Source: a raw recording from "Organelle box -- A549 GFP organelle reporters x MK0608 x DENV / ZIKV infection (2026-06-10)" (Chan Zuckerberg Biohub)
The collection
Live A549 human lung adenocarcinoma cells carry one GFP organelle marker and one mCherry virus reporter, with or without dengue or Zika virus, and with MK-0608 (an inhibitor of viral genome replication) or its solvent DMSO. With this marker, the archive filmed uninfected and dengue-infected wells, each with drug or DMSO.
This movie: one field of well 09, uninfected, with 30 µM MK-0608. Top left, GFP-tagged TOMM20 (mitochondrial outer membrane), a maximum projection that may not span the whole cell depth. Top right, label-free phase, one plane. Bottom left, the mCherry reporter pAL40, a dengue infection sensor; from general knowledge, such sensors sit in the endoplasmic reticulum and move into the nucleus once cut by viral protease. Bottom right, merge: GFP green, mCherry magenta. Four frames, at 0, 6, 12 and 18 h after the first; cells can move, divide or detach unseen between them. 0.352 µm per pixel. Contrast is fixed, gamma 0.7; the brightest parts can saturate. Bleaching, drift and focus are uncorrected. Fields of one well may overlap and are not independent replicates.

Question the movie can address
Without virus but with the drug, what do the mitochondria, the sensor signal and the cells look like over 18 h, and does anything change?

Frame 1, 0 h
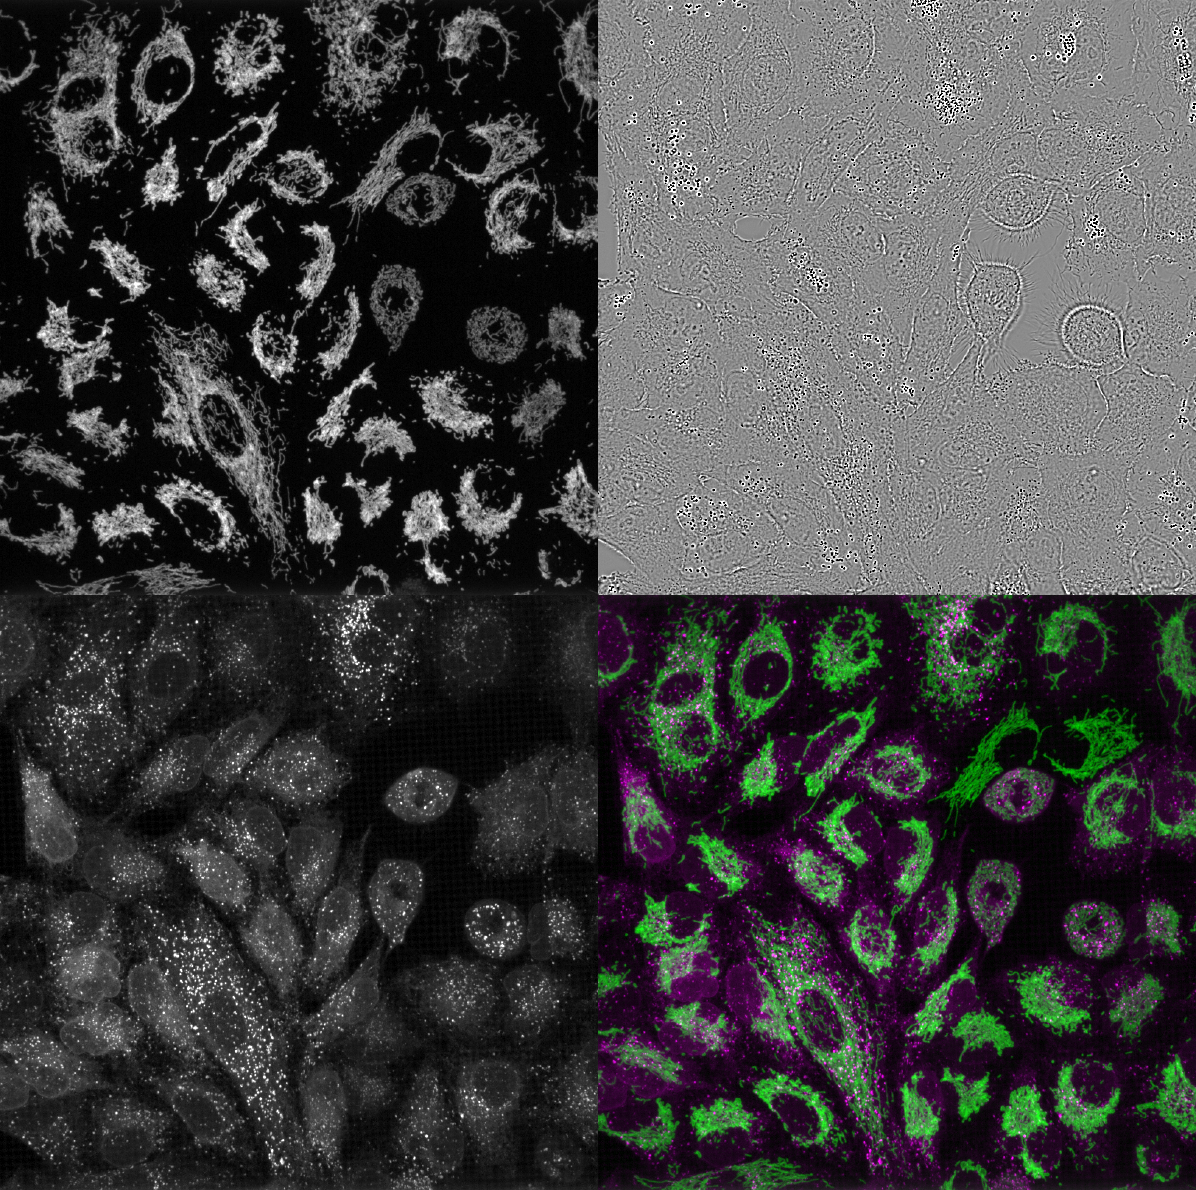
These A549 lung carcinoma cells form a crowded sheet, each carrying TOMM20-GFP on the mitochondrial outer membrane and, at very different levels, the mCherry sensor. Mitochondria normally divide, fuse and ride along microtubules, so their shape reports on cell health. With no virus there is no viral protease to cut the sensor, and MK-0608, a nucleoside analogue aimed at the viral polymerase, has no viral target. The experiment therefore asks whether the drug alone disturbs the cells; related 2'-C-methyl nucleosides inhibit mitochondrial RNA polymerase in vitro [PMC3499576].

At the start, the mitochondria look healthy: most cells hold dense tubular networks around or to one side of the nucleus, and one large, spread cell extends long filaments along its axis. Three compact cells beside a gap are probably in mitosis. Radiating fibres anchor them in phase, their dimmer mitochondria are short and spread evenly through the cytoplasm, and the sensor leaves only a small dark centre, about 7 to 10 µm long, with no nuclear rim, as a chromosome mass would. In other cells, retraction fibres form at mitotic entry [PMC9106588], though loosening from the dish can also make them [PMC10165398].

Elsewhere the sensor is diffuse with many puncta. Several nuclei are darker than their cytoplasm, others are as bright or slightly brighter, so some nuclear signal exists without infection. The puncta are probably lysosomes, where red fluorescent proteins resist acid and proteases [PMC10085801], or aggregates. Two cells at the gap have ordinary TOMM20 but almost no sensor, which suggests uneven expression.

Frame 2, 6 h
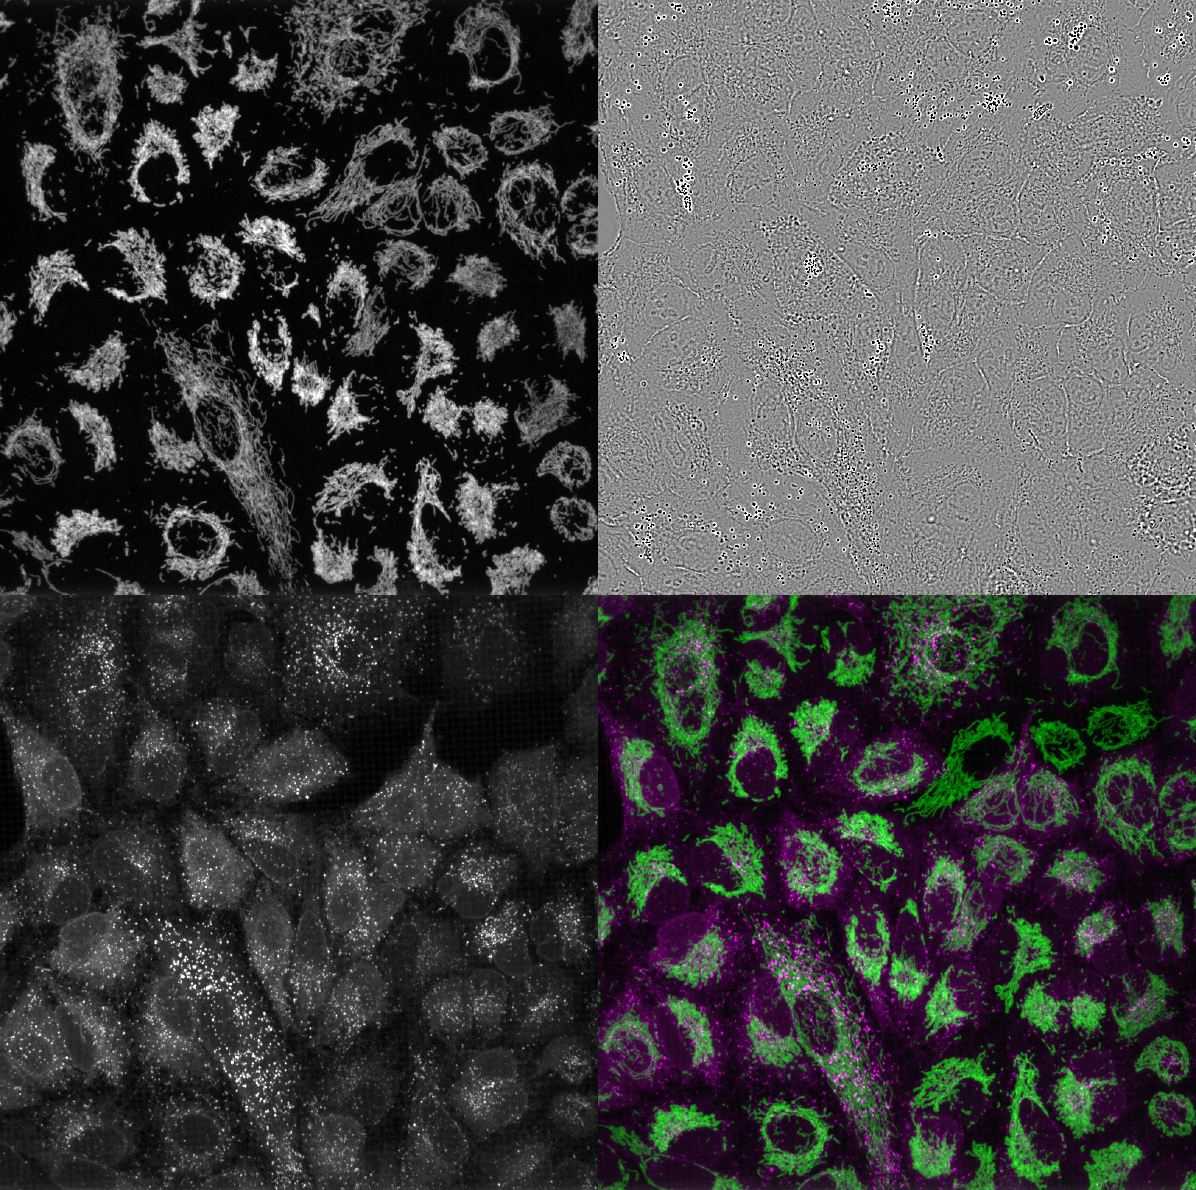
The cells are still dividing and spreading despite the drug. The gap has closed, and the three compact cells beside it are no longer there as such. Where the uppermost stood, two touching cells share its strong sensor signal and relatively dim TOMM20. Where the one with the coarsest sensor puncta stood, two small cells now carry such puncta. These are probably daughter pairs, which favours the idea that the compact cells were in mitosis, though no separation was caught; the third one's fate is less clear. In the touching pair the mitochondria have lengthened into long filaments around each nucleus, as fusion rebuilds the network after mitosis in other cells [PMC8595210]. One of the two sensor-poor cells has likewise given way to two smaller cells without sensor, so that group now numbers three. Two compact neighbours with thick phase texture at the lower right edge may be another recent pair.

Most other mitochondria remain tubular, and the large spread cell keeps its long filaments. A few cells show shorter, blunter mitochondria, perhaps from ordinary fission or focus, and nothing ties them to the drug. The sensor keeps its puncta and mixed nuclear levels, with no field-wide move into nuclei, as expected without viral protease.

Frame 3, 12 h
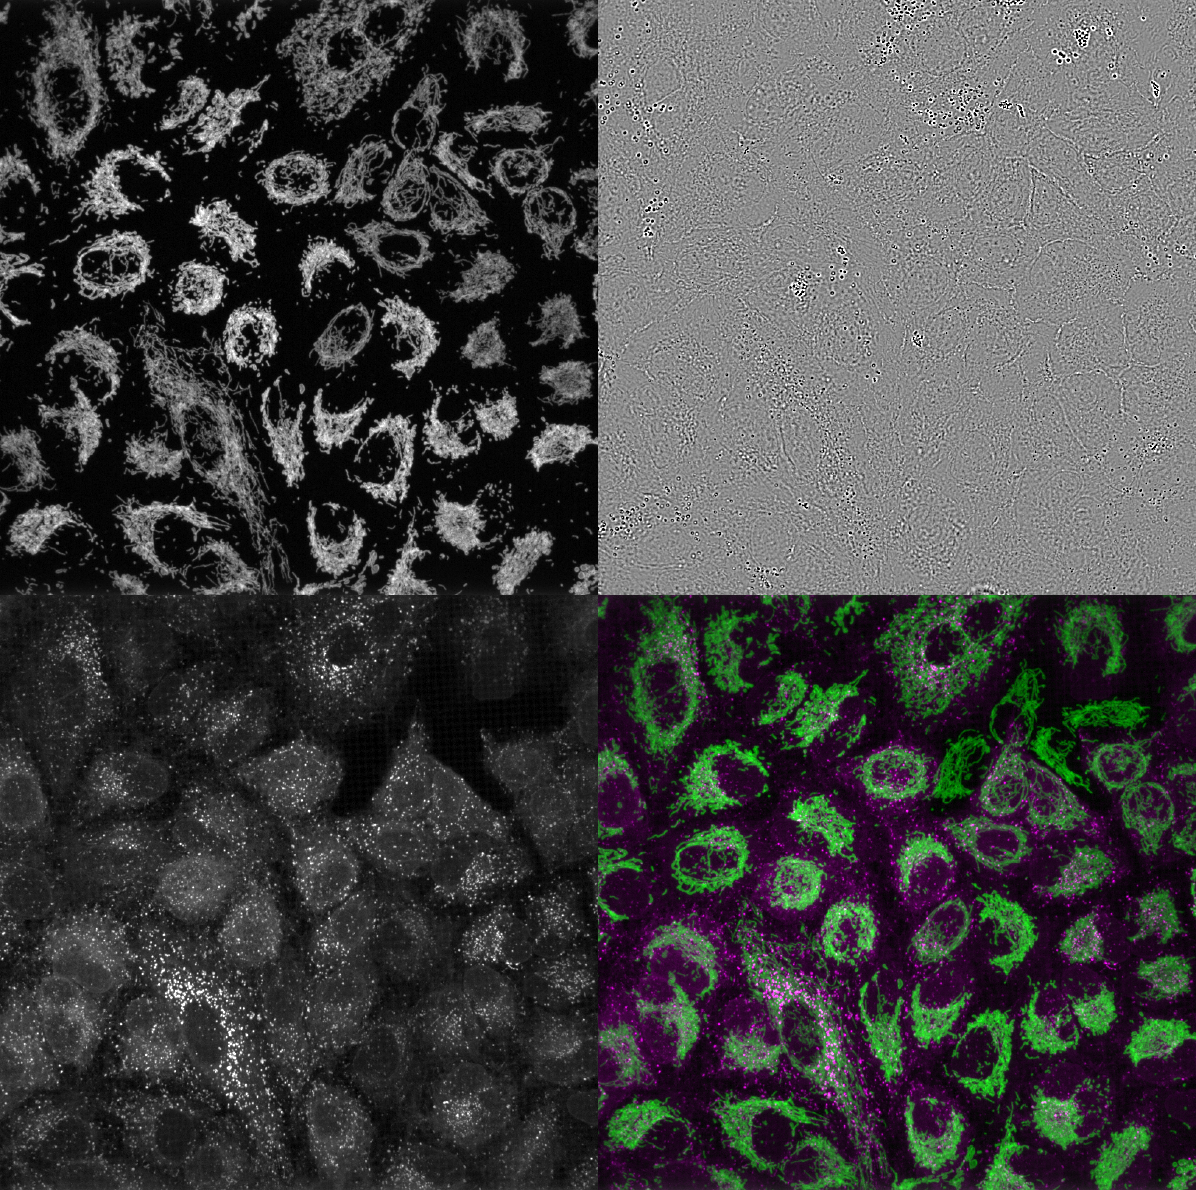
The sheet keeps rearranging and probably dividing, with no sign that the drug is harming it. At 6 h a long cell with almost no sensor lay beside the sensor-rich pair; now two smaller cells with fine TOMM20 networks and the same lack of sensor occupy its surroundings. They are probably its daughters, though migration could also explain this. The other two sensor-poor cells persist nearby, so the group now numbers four. The sensor-rich pair stays in contact. The compact pair at the edge can no longer be recognised, so it may have spread or left the field; phase contrast has also weakened across the whole field, so its lost texture does not show flattening.

The large spread cell keeps long mitochondrial filaments that reach past the edge of the field. Its sensor puncta crowd against one pole of the nucleus and along one flank. The flank bias was already present at 6 h, and the puncta lie no closer to the nucleus overall (median about 11 µm at both times), so this is local rearrangement and gives no evidence of net inward transport. Its nucleus remains dark, so this is not sensor activation.

Elsewhere, tubular rings and crescents still dominate, and shorter mitochondria remain confined to a few cells. Nuclear sensor levels stay mixed, without a field-wide shift.

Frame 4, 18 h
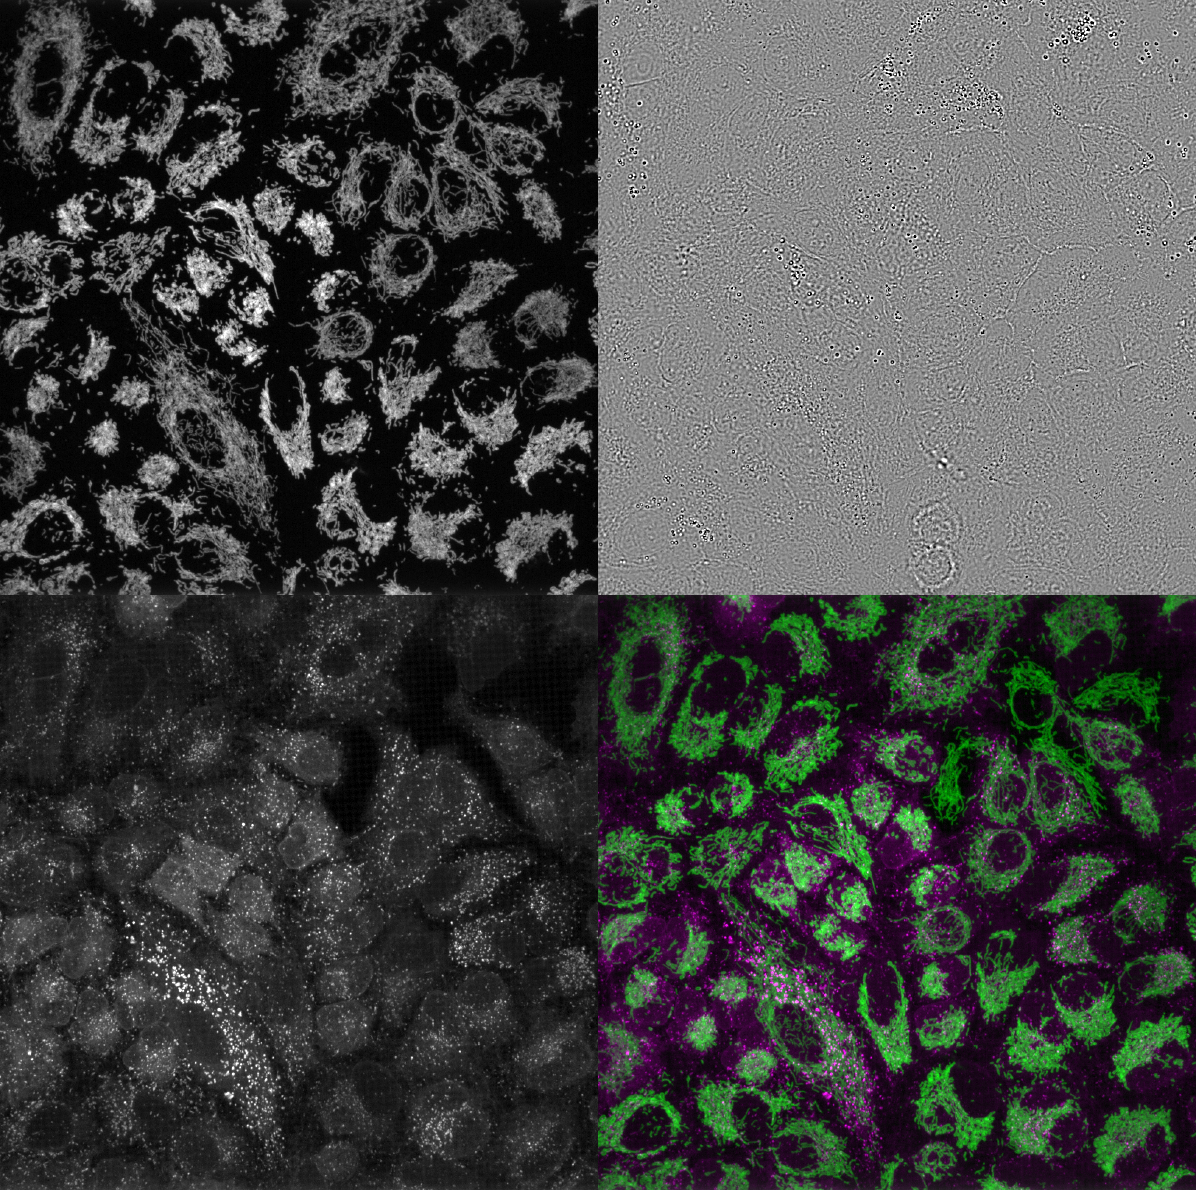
Cells are probably still dividing, so some keep cycling after 18 h of filming in the drug. Beside the upper end of the large spread cell, two cells with rounded mitochondrial rings and relatively strong diffuse sensor have given way to four smaller cells with similar sensor signal, as expected if each divided. Several small cells also now lie along its other flank, though migration could contribute. Near the lower edge, two touching rounded cells in phase lie over TOMM20 networks that are not broken up, so they may be a recent pair; loosening cells remain possible.

The four small cells carry short, blunt mitochondria, much like those of the two cells they replaced. In other cells, Drp1 splits mitochondria for mitosis and fusion rebuilds the network afterward [PMC8595210], so recent division may keep them short. Across the field, short forms are not clearly more common than at 12 h. The four sensor-poor cells keep long filaments. So does the large cell, but its lower end, which had run out of the field, has drawn back inside it while its upper end reaches farther along the sheet, so this cell is still moving. This argues against uniform drug damage.

The large cell's sensor puncta are no longer packed as tightly at the nuclear pole but still favour one flank, and its nucleus stays dark. No field-wide nuclear shift appears, consistent with absent viral protease.

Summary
These uninfected A549 cells carry TOMM20 on a mitochondrial network that fission, fusion and microtubule transport keep remodelling, plus a sensor that should stay uncut without dengue protease. At 0 h most mitochondria formed tubular networks around or beside the nucleus, and three compact cells bordering a gap in the sheet, with retraction-like fibres and a small sensor-dark centre, were probably in mitosis. By 6 h spread cells had filled the gap, including a touching, sensor-rich pair and a puncta-rich pair, probably daughters of two compact cells; the first pair's mitochondria had lengthened. Cells almost without sensor went from two at 0 h to three at 6 h and four at 12 h, probably by division. By 18 h four small cells with short, blunt mitochondria had replaced two similar ones beside the large cell. No separation was caught, so these lineages are inferred. The large cell stayed undivided in the frames, kept long filaments and drew in its lower end between 12 and 18 h. Sensor signal remained mixed among nuclei, without a field-wide shift.

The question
Largely, for overt effects. Through 18 h in the drug, the sheet stays intact, the gap closes (0 to 6 h) and cells probably divide in every interval, while the area covered by mitochondria rises from about 31 to 40% of the field. Mitochondria remain mostly tubular in all four frames; the share of short forms shows no clear rise, though overlap in dense networks makes that measure coarse. Two uninfected DMSO fields also crowd over 18 h and contain similar short forms, so nothing here points to the drug. The sensor keeps its puncta and mixed nuclear levels; in a dengue-infected DMSO field most nuclei become bright by 12 h, a change that never appears here. So the movie shows no overt toxicity or sensor activation. Mild effects would need more matched fields and wells, and TOMM20 does not measure mitochondrial function.

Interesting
First, three neighbouring compact cells look mitotic together at 0 h, and at least two probably became daughter pairs by 6 h. They could be sisters or cousins dividing in step, or cells near free space entering mitosis more readily. The mitotic look is fairly secure, the synchrony may be chance; a DNA marker with imaging every few minutes would test it.

Second, a sensor-poor group with ordinary, filamentous TOMM20 persists beside sensor-rich cells and doubles from two to four by 12 h, staying at four at 18 h. Sensor silencing or loss may be inherited, leaving cells that could be infected yet unreported. A DMSO field also holds such cells, so the drug is not needed. I am confident in the persistence and count, less in the lineage. Frequent tracking, sorting and regrowth, and viral-antigen staining after infection would test both.

Third, the large, puncta-rich cell shows no division while smaller neighbours probably multiply. Its puncta shift locally, packing against one nuclear pole at 12 h and loosening by 18 h, with no net move toward the nucleus. It may be polyploid or senescent, with many lysosomes, but 18 h is too short to show arrest. DNA content, EdU, LAMP1 and senescence-associated β-galactosidase, with and without drug, would help.

